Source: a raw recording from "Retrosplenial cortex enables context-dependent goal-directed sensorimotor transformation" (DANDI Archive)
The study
Thirsty head-fixed mice learn to lick for water within 1 s of a 3 ms single-whisker deflection, but only in one of two background noises, alternating every 20 trials. Licking after a 10 ms tone is always rewarded. The authors image left dorsal cortex to ask how context changes activity flow from sensation to movement.

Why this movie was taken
One of many sessions, from the calcium-insensitive controls. Awake female mouse PB191 carries GFP (line inferred), so brightness changes reflect blood, movement or stray light, not calcium. Widefield fluorescence through the cleared skull; single cells are not resolved. One grey panel shows dF/F minus each pixel's 25th percentile in the clip, -2.0% (black) to +4.3% (white). Anterior right, lateral up, midline along the bottom; possibly rotated or mirrored. The top right corner is outside the brain and can flicker. 27.8 µm pixels; 2x enlarged. 187 frames over 29.76 s, about 0.16 s apart, each averaging 8 raw frames; 0.8 px smoothing, no haemodynamic, motion or bleaching correction. Pink noise (whisker rewarded): whisker 2.9 s, lick ~3.2 s; whisker 15.9 s, lick ~16.4 s; tone 28.7 s, lick ~29.1 s; all watered. Other movements are unlisted.

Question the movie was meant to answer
Without a calcium signal, does brightness change around stimuli and licks, and if so where and when?

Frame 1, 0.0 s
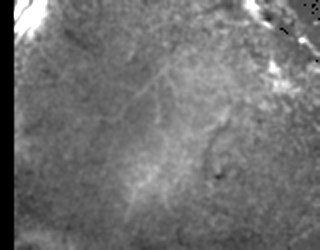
The system is the left dorsal cortex of an awake, thirsty mouse, its sensory and motor areas fed by a branching network of pial vessels. Normally, a whisker deflection excites barrel cortex, activity reaches motor areas, and the mouse licks; active tissue then draws extra blood through arteriole dilation, typically starting within about a second and peaking later. Here the fluorophore is GFP, which does not report calcium. Haemoglobin absorbs both excitation light and GFP emission, so more blood should darken the tissue and less should brighten it. The experiment asks how much whisker, tone, lick and body movement alter the light without any calcium signal.

No listed stimulus has yet arrived; the first whisker deflection is at 2.9 s. Even so, the cortex is not uniform: a diffuse zone from medial, mid-hemisphere cortex toward anterolateral cortex sits above each pixel's low baseline, with slender vessel branches brighter still. Those vessels and their territory probably hold less blood now than at their dimmest moments, as slow spontaneous vasomotion would produce. One more anterior vessel has adjoining bright and dark edges, which suggests slight brain displacement instead. One frame cannot separate these, nor rule out blood changes left over from earlier behaviour.

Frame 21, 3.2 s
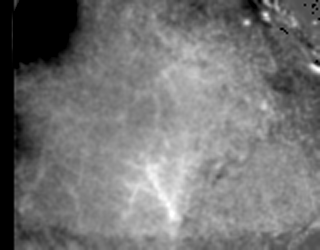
The mouse is probably already moving before the whisker stimulus, and that movement alters the light without any calcium signal. By 2.6 s, 0.3 s before the deflection, the posterolateral edge has flipped from bright to dark. By 3.2 s, near the first lick, the dark area has spread inward with a smooth border that ignores vessels. Such a large, fast loss fits tissue or an appendage shading the window, or head-tissue displacement, better than added blood.

Medial cortex holds two crossing vessels. The posterior one has stayed bright since the start, as slow vasomotor narrowing would allow. The other converges on the midline; it flashes at 2.1 s, fades, then forms a vivid fork by 3.2 s. This is early for sensory hyperaemia, which should darken tissue anyway. Probably the midline vessel briefly holds less blood as posture or venous pressure changes, or it shifts slightly.

Nearly the whole cortex also brightens, by about 0.9%, between 2.9 and 3.2 s. Barrel cortex does not stand out, so a body-wide movement or pressure change fits better than a whisker response.

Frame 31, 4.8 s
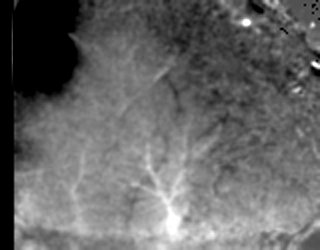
The cortex now probably shows two vascular responses in opposite directions, neither of them involving calcium. The medial fork, probably veins draining toward the sagittal sinus, brightens and thickens at the midline after the first lick, staying strong from about 3.5 to 4.5 s before its overall brightness falls. Less blood in these veins would do this: when mice start running, haemoglobin falls early in large midline draining veins [PMC11931294]. Vessel displacement could contribute.

Arterioles instead probably fill. Anterolateral cortex darkens inward from its margin from about 4.0 s, then more abruptly between 4.5 and 4.8 s, when thin, curved dark vessels stand out. The posterior medial vessel, bright beforehand, dims from 4.0 s and is darker than its surroundings by 4.6 s, while the fork beside it stays bright. Arteriolar dilation fits, about 1 s after the lick, and orofacial sensorimotor cortex is a plausible source for the anterolateral part. The last step is fast, so movement or a pressure change may add to it.

The posterolateral shadow enlarges by 3.5 s and then largely holds, suggesting sustained obstruction or posture.

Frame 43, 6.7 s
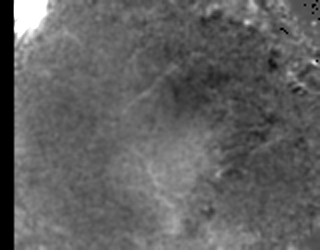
Arterioles supplying medial and anterolateral cortex probably dilate and then relax, without any calcium signal. The posterior medial vessel is darkest at about 5.0 to 5.3 s, then recovers by 6.4 s. Anterolateral tissue keeps darkening until about 5.8 s, roughly 2.5 s after the first lick, with branching dark vessels inside it. Supply vessels leading and tissue following fits arterial filling. The fork beside the dark medial vessel stays bright throughout and no paired edges appear, so neighbouring vessels truly change in opposite directions, which a uniform shadow, lamp change or brain shift cannot explain. Sensorimotor activity is a plausible driver, though arousal could be too. From 6.1 s the darkening recedes, leaving a diffuse patch in mid-lateral cortex.

The mouse probably shifts posture between 6.4 and 6.7 s: the posterolateral shadow vanishes abruptly and its corner turns bright, too fast for blood to clear, while paired bright and dark edges appear anteriorly. The fork, already weakening with a partial rebound at 6.4 s, fades sharply then too, hinting that posture helped alter its venous filling or position.

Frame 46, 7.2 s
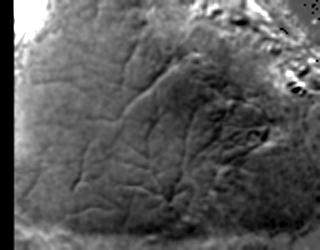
The brain is now probably shifting under the window as the mouse moves, about 4 s after the first deflection and with no listed stimulus. Nearly every pial vessel gains a dark edge beside a bright one by 6.9 s; the pairs soften at 7.0 s and return more strongly at 7.2 s. Dilating vessels would not reverse this fast, nor pair their edges the same way across the cortex. Dark edges lie mostly on the lateral and posterior sides, so the absorbing vessels probably moved that way from their usual position, by a small, unmeasured distance.

Medial and anteromedial cortex also darken by 7.2 s, while the posterior and lateral margins brighten. Tilt or altered lighting probably explains this opposing pattern, though a blood-pressure change could add to it. The mid-lateral dark patch persists, but its blood signal can no longer be read cleanly.

The fork region shows dark and bright edges together, so the veins' filling cannot be judged now. The neighbouring opposite pair at 5.1 s had no such edges and is a different pattern.

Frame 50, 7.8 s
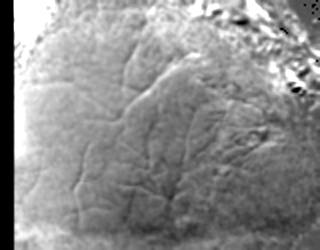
The brain probably swings further under the window and then settles partway back, as the cortex regains light within half a second. Displacement peaks at 7.4 s, when the dark vessel edges and the medial and anteromedial darkening are deepest. By 7.5 s the edges soften, and between 7.5 and 7.8 s nearly the whole cortex brightens, most strongly along the posterior and lateral margins and least near the midline. A rise this fast, graded inward from the margins and crossing vascular territories, fits posture, tilt or stray light better than blood draining from tissue, although a fall in blood volume could contribute.

The mid-lateral dark patch also largely disappears. Arterioles may be relaxing there, but the simultaneous general brightening makes that impossible to isolate. The long oblique vessel keeps its bright edge while its dark partner thins, so the brain probably has not fully returned.

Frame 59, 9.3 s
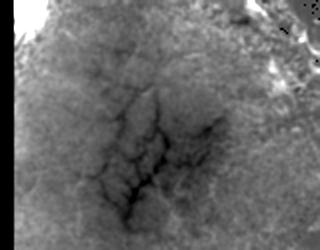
Pial arterioles in medial, mid-hemisphere cortex are probably dilating again, adding blood that absorbs GFP light. A trunk near the midline is faintly dark from about 8.0 s, a branching tree is clear by 8.6 s, and it darkens and broadens steadily through 9.3 s, out to lateral twigs with loops. It is the medial vessel that darkened at 5.1 s, now more strongly. Looped interconnections are typical of mouse pial arterioles [PMC6026131], and tissue between the branches darkens too, as expected if smaller vessels also fill. The branches lack bright partners and keep deepening while displacement fades, so movement explains them poorly.

The tree emerges 5 to 6 s after the whisker deflection but only 1 to 2 s after the posture shift began. Body movement or arousal is therefore a likelier driver than the whisker; fidgets in head-fixed mice do drive much spontaneous cortical blood change [PMC8802326]. Trunk or limb sensorimotor cortex may lie here, though no map confirms this.

The brain meanwhile settles back: paired edges soften by 8.3 s and are mostly gone by 9.3 s. The far medial margin darkens at 9.0 s and recovers by 9.3 s, while posterior and lateral cortex dims, probably another tilt or lighting change.

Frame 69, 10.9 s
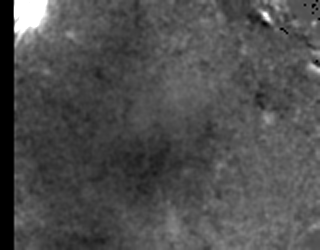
The medial arterioles probably reach peak dilation and then relax, while the tissue they feed stays blood-rich a little longer. The tree's trunk is broadest at about 9.4 to 9.8 s, when a dark haze fills the tissue anterior to it. The branches then thin by 10.1 s, become faint by 10.6 s and are gone by 10.9 s, leaving only a diffuse dark patch. Arterial dilation ends within seconds while veins change their volume far more slowly in other awake-mouse imaging [PMC8802326], so slower tissue and venous clearance would fit. The rise and fall takes roughly 2 s with no listed stimulus, so movement or arousal remains the likelier driver.

At 9.9 to 10.1 s the medial fork returns as a bright vessel crossing the dark trunk, nearly vanishes by 10.2 s, and flashes again at 10.7 s. The crossing confirms that fork and tree are separate vessels, as expected for veins and arterioles, changing in opposite directions. Such brief flashes suggest venous pressure or slight displacement, which may also have hastened the tree's fading. Posterior and lateral cortex dims from 10.4 s, through broader blood gain or changed light.

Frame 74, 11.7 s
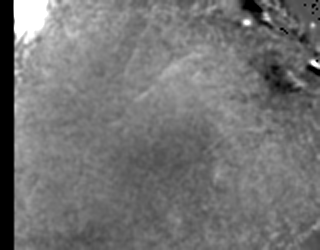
The mouse probably makes another brief movement, 5 s before the next listed stimulus, while blood added to medial cortex is still clearing. The posterolateral corner flips from bright to dark by 11.0 s and back by 11.4 s, and posterior and lateral cortex dims, then brightens broadly through 11.7 s. Tissue blood would hardly reverse so abruptly, so shading, tilt or stray light fits better, though falling blood volume could add to the later rise.

The medial fork brightens at 11.2 s, while the corner is dark, and fades as it recovers. The same pairing occurred around the first lick, which strengthens the link between posture and venous filling or displacement. The long oblique vessel's bright edge returns from 11.2 s and is clear by 11.4 s, suggesting a small brain shift.

The medial dark patch outlasts these swings, as local blood should. It is still distinct at 11.4 s and weaker by 11.7 s, without its arterial tree, consistent with slow capillary and venous clearance.

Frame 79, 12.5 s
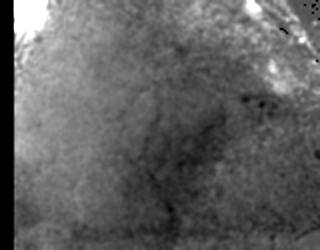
The mouse probably moves again, shifting the brain briefly, and blood then appears to refill medial cortex, more than 3 s before the next listed stimulus. By 11.8 s a dark fork converging on the midline jumps into view within the lingering patch, while the long oblique vessel's bright edge sharpens. Its layout is that of the draining veins, not the arterial tree of 9.3 s. Veins would hardly fill this visibly in 0.16 s, so displacement or a pressure pulse is likelier. Paired vessel edges strengthen at 12.0 s and soften by 12.2 s, when the fork has nearly gone.

From 12.3 to 12.5 s the arterial branches begin to darken again and a dark band deepens anterolateral to them, as the paired edges fade; the veins' midline root also darkens. Renewed arteriolar filling, driven by movement or arousal, fits this local deepening. Anterior cortex dims broadly too, while posterolateral cortex stays brighter, so tilt or lighting probably adds to it.

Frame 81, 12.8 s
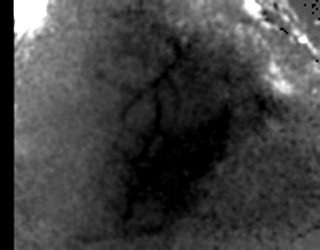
Cortical arterioles are probably dilating strongly, and the tissue they feed is filling with blood, about 3 s before the next listed stimulus. At 12.6 s the looped arterial tree of 9.3 s darkens again, and the midline venous root that was dark at 12.5 s fades. By 12.8 s the dark band merges into a broad patch from medial to anterolateral cortex that swallows the medial branches, its core at the display's lower limit. Lateral to it, a branching vessel darkens and thickens in step, without the bright partner edges displacement would leave.

This thick limb enters from the lateral side, as middle cerebral artery branches do, and joins the medial loops. Mouse pial arterioles form such loops most often where neighbouring cerebral artery territories meet [PMC6026131], so the tree may be fed from both sides. Vessels and surrounding tissue darkening together favour added arterial blood. The movement about 1 to 1.8 s earlier is a plausible driver, through sensorimotor activity or arousal. The change is fast, and posterior cortex dims more mildly, so pressure or lighting may contribute.

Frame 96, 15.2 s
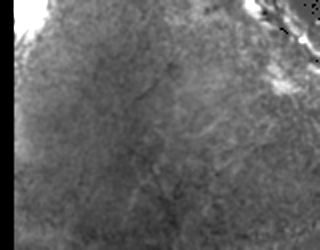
Cortical arterioles probably relax, and the extra blood then clears through tissue and veins, without any calcium signal. The patch is deepest at 13.0 s. The lateral tree is still dark at 13.1 s, fades by 13.6 s and has almost gone by 14.1 s, while the patch retreats from anterolateral cortex to a medial core that outlasts it. As that core lightens, a dark fork converging toward the midline stands out from 13.9 to 14.4 s, then blurs and weakens. It lies on the veins of the earlier bright fork, so these now probably hold more blood, as expected late in drainage.

The medial arterial tree meanwhile turns from dark to brighter than its surroundings, from about 14.1 s. Arterioles narrowing while neighbouring veins stay full explains these opposite signs better than uncovering by fading haze, though slight displacement may contribute. This ordered recovery over about 2 s supports a blood-volume change better than shading.

Cortex is fairly even by 15.2 s, 0.7 s before the next whisker deflection. The arterial tree is still brightening, however, so the stimulus will not meet a perfectly still baseline.

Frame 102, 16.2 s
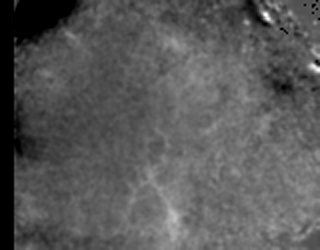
The mouse probably makes a movement between the whisker deflection at 15.9 s and its lick at about 16.4 s, and this alters the light without any calcium signal. The posterolateral corner is still bright at 16.0 s, then flips to dark by 16.2 s, as does the anterolateral margin. Shading or head-tissue displacement fits such abrupt changes at the margins, before any registered lick. In the first trial the flip preceded the deflection; here it follows, so a whisker-triggered movement is possible but not required.

Two kinds of medial vessel change on different clocks. The arterial tree's trunk, posterior to the fork, brightens slowly from 15.2 to 15.8 s, before the stimulus, probably because its arterioles are still narrowing after the 13.0 s surge. The midline veins, dark at 15.2 s, turn bright from 16.0 s and dominate by 16.2 s. Venous emptying or slight displacement could do this, and its recurrence with the corner flip strengthens the posture link. Medial and anteromedial cortex brightens mildly too, but no distinct patch marks barrel cortex, and arterial dilation is not yet evident.

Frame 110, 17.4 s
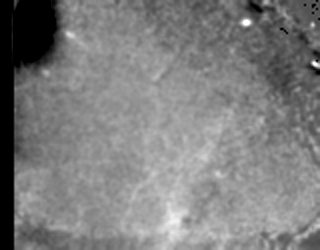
The mouse probably moves the tissue around the window around its lick at about 16.4 s, covering posterolateral cortex without any calcium signal. The corner shadow jumps inward between 16.3 and 16.6 s with a sharp border that ignores vessels, holds to 17.0 s, then retreats. Two small bright features it hid reappear in place by 17.4 s, as expected if something such as skin or an ear blocked the light. The surrounding cortex dims at 16.6 s and rebounds broadly by 17.3 s, too fast for tissue blood alone.

The midline limb of the medial fork thickens and stays bright from 16.3 to 17.0 s, then blurs as a diffuse bright band spreads anterolaterally from it. Reduced venous blood would fit, though tilt or displacement could contribute.

A small anterolateral dark spot deepens at 16.8 to 17.0 s but fades by 17.4 s. One second after the lick, the first trial's spreading anterolateral darkening has not recurred, so that response is not yet shown to be reproducible.

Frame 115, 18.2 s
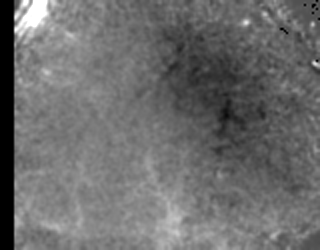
Arterioles over anterolateral and mid-lateral cortex are probably dilating again, adding light-absorbing blood without any calcium signal. A faint darkening at 17.8 s, about 1.4 s after the lick, deepens through 18.2 s, when a forked dark vessel stands out in its anterior part, close to where one darkened after the first lick. The long oblique vessel turns from bright to dark by 17.9 s; filling could do this, but a slight brain shift could too. The medial arterial tree dims only slightly and does not turn dark, so this response is more confined than the first.

The posterolateral obstruction withdraws over the same period, mainly from 17.8 s, and its corner is bright by 18.2 s. Posture may therefore contribute, but the darkening is separate from that shadow and follows vessels. Converging medial veins, bright and branched at 17.6 to 17.8 s, then weaken, probably refilling or shifting.

The first trial's anterolateral darkening thus recurs with similar post-lick timing. Overlapping cortex also darkened at 13.0 s without a listed stimulus, so licking, movement or arousal could drive it, not specifically the whisker.

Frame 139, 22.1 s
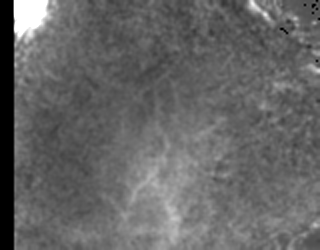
Blood added to anterolateral cortex probably peaks and then clears, without any calcium signal. The darkening deepens and spreads into anteromedial cortex by 18.9 s, about 2.5 s after the lick, while its forked vessel blends into the surrounding tissue. It recedes by 19.5 s, leaving a mid-lateral haze that has mostly gone by 21.4 s. The peak timing resembles the first trial's, supporting a repeatable post-lick blood response, but the whole cortex also dims at 18.9 s and the anterolateral margin flares at 19.5 s, so movement or stray light contributes.

Medial arterioles instead probably narrow. The vessel brightening from 19.5 s, with a diffuse band around it, is the looped tree that was dark at 9.3 s, and it brightens steadily until about 21.6 s. Vessel and tissue brightening together over 2 s fits constriction better than displacement.

The veins behave differently. They stay faint until the posterolateral corner briefly darkens at 21.6 s; the midline limb brightens then and is clear from 21.9 to 22.1 s. Another small movement that changes venous filling or position fits. Posterior and lateral cortex dims by 22.1 s, for unclear reasons.

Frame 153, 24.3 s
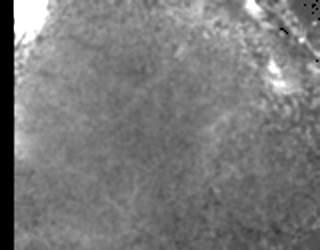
Medial arterioles probably widen again and refill the tissue around them, reversing the narrowing of the previous 2 s, more than 4 s before the tone. The arterial tree fades first, dimming from 22.2 s and level with its surroundings by 23.0 s, while the midline vein is still bright at 22.4 s; both and their diffuse band have nearly gone by 23.2 s. Vessels and tissue fading together over about a second fits returning blood, without any calcium signal. A dark spot that flickers at the anterolateral margin from 22.4 to 22.7 s hints that a small movement accompanied it.

Movement probably interrupts this. At 23.5 s and again at 23.8 s the midline vein briefly returns, while the long oblique vessel gains paired bright and dark edges and posterior cortex brightens broadly; by 24.0 s both have largely gone. A small brain shift or pressure pulse fits better than blood leaving and returning. Bright patches growing along the anterolateral margin from 23.2 s also suggest tissue movement or stray light. Mid-hemisphere cortex dims at 24.0 s but evens out by 24.3 s without a dark arterial tree, so strong dilation is not established.

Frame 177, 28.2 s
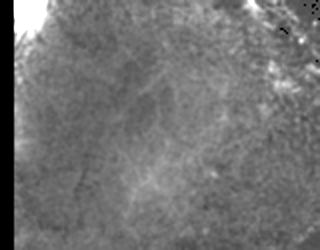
Medial arterioles probably narrow slowly and the tissue they feed loses blood, while mid-lateral cortex holds a little more, with no listed stimulus and no calcium signal. From about 25.4 s the looped medial arterial tree brightens, with the surrounding tissue following; by 27.5 s it runs as a thin bright vessel through a diffuse band that persists at 28.2 s. This roughly 2 s build-up, without clear paired edges, favours reduced blood volume over displacement here. The midline vein stays faint apart from a flash at 27.4 s. A mid-lateral dark patch appears at 26.9 s, weakens at 27.5 s, and at 28.2 s flanks a bright oblique vessel. Local filling is plausible, but no dark arterial tree shows dilation.

The whole cortex also dims by 25.0 to 25.6 s, brightens at 26.2 s, dims at 26.9 s and recovers by 27.5 s. Blood pressure, breathing or illumination could cause these swings. The posterolateral corner stays bright, so the earlier obstruction does not recur. The bright anterolateral patches fade by 25.6 s and partly return, probably through tissue shift or stray light.

The tone, 0.5 s away, will therefore meet an uneven, drifting baseline.

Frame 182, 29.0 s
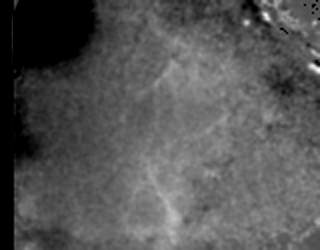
The mouse probably starts moving around the tone at 28.7 s, before its lick at about 29.1 s, again altering the light without any calcium signal. The bright posterolateral corner already shrinks from 28.5 s, slightly before the tone, turns dark in part by 28.8 s, and by 29.0 s is covered by a smooth-edged shadow that ignores vessels. Skin or an ear covering the window fits best. The anterolateral bright patches also give way to dark by 29.0 s, suggesting wider head-tissue movement, and posterior cortex dims.

The fork's midline vein flashes at 28.3 s, before the tone, fades at 28.5 s, then returns and dominates by 29.0 s. Venous emptying or displacement could do this; the first flash shows that neither tone nor shadow is required. No arterial darkening has followed yet, as expected only 0.3 s after the tone.

The shadow now accompanies all three licks, including this tone trial, and brief versions came at 11.0 and 21.6 s with no listed event. It therefore reflects movement, often around licking, rather than a whisker-specific response.

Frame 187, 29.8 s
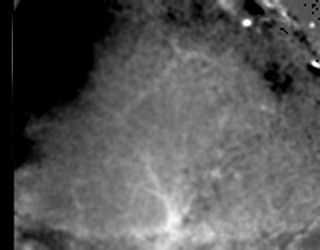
The mouse probably keeps tissue over the posterolateral window as it licks, while medial veins lose blood or shift, without any calcium signal. The shadow jumps inward between 29.0 and 29.1 s, around the lick, grows slightly by 29.3 s and then mostly holds. This step-then-hold course and the irregular border crossing vascular territories fit skin, fur or an ear blocking light.

The medial fork thickens from 29.1 s and gains finer side branches by 29.4 to 29.8 s, joined by a bright band along the midline. That layout supports veins draining toward the sagittal sinus. Similar brightening around all three licks, including this tone trial, points to licking or posture rather than the whisker, although displacement remains possible.

A ragged anterolateral dark spot deepens beside intensifying bright spots, probably mostly through tissue shift. No broad arterial darkening has appeared 0.7 s after the lick. Because earlier responses developed after 1 to 2.5 s, the movie ends too soon to test whether tone trials evoke one.

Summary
In dorsal cortex, active neurons and arousal widen pial arterioles, and veins drain the blood toward the midline. GFP does not report calcium here, but haemoglobin absorbs its light, so added blood darkens the tissue.

Three processes probably overlapped:
- Movement: Around each lick (about 3.2, 16.4 and 29.1 s), tissue or an appendage probably shaded posterolateral cortex, starting by 2.6 s in the first trial, before the whisker deflection; brief shadows also came at 11.0 and 21.6 s. The brain shifted without a listed stimulus at 6.7 to 7.8 s, giving vessels paired bright and dark edges.
- Arteriolar change: Anterolateral cortex darkened from 4.0 to 5.8 s and from 17.8 to 18.9 s, then recovered. A looped medial arterial tree darkened at 5.1 s, more strongly at 8.6 to 9.8 s, and again as a broad patch peaked at 13.0 s. It brightened, probably narrowing, at 14.1 to 15.8, 19.5 to 21.6 and 25.4 to 27.8 s.
- Venous change: A separate midline fork brightened around all three licks and in brief flashes between them, through blood loss or displacement.

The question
Partly answered. Brightness clearly changes without a calcium signal. Around licks, posterolateral cortex darkens and the midline veins brighten. Anterolateral cortex darkens 1 to 2.5 s after both whisker-trial licks; the clip ends too early to test the tone trial, but another control mouse shows the same darkening after a tone lick as after whisker licks. No distinct barrel-cortex patch appears within 0.3 s of either deflection: the first coincides with about 0.9% brightening of the whole cortex, the second with medial brightening and posterolateral dimming. Weak or brief signals could be missed.

Changes of similar size occur without listed stimuli (7.4, 13.0 s). Three trials, no movement record and no haemodynamic correction cannot separate stimulus, lick, posture and arousal. Many matched trials, including quiet and no-lick ones, are needed.

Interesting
1. Spontaneous arterial filling. The 13.0 s patch followed movement between trials. It spread wider than the post-lick darkening and was about as deep anterolaterally. Body movement or arousal may drive cortical blood as much as this task does; fidgets drive much spontaneous blood change in head-fixed mice [PMC8802326]. Confidence is moderate for added blood, low for its cause. Test with 530 nm reflectance, pupil and body video, and adrenergic blockade.

2. Veins and arterioles in opposite directions. After the first lick the midline veins stayed bright while the arterial tree beside them turned dark. At running onset, midline draining veins lose haemoglobin before arteries gain it, perhaps making space inside the skull [PMC11931294]; licking may do the same. Confidence is moderate; displacement could add to the venous part. Test with two-photon measurement of vein and arteriole diameter and depth during licking.

3. Blood leaving in sequence. After 13.0 s the lateral tree faded by 14.1 s, the medial tissue core lasted longer, and the midline veins were dark at 13.9 to 14.4 s while the arterial tree turned bright. This fits arteriole, tissue and vein drainage. Confidence is moderate for the order, low to moderate for the venous step. Test by labelling plasma and tracking each vessel class.

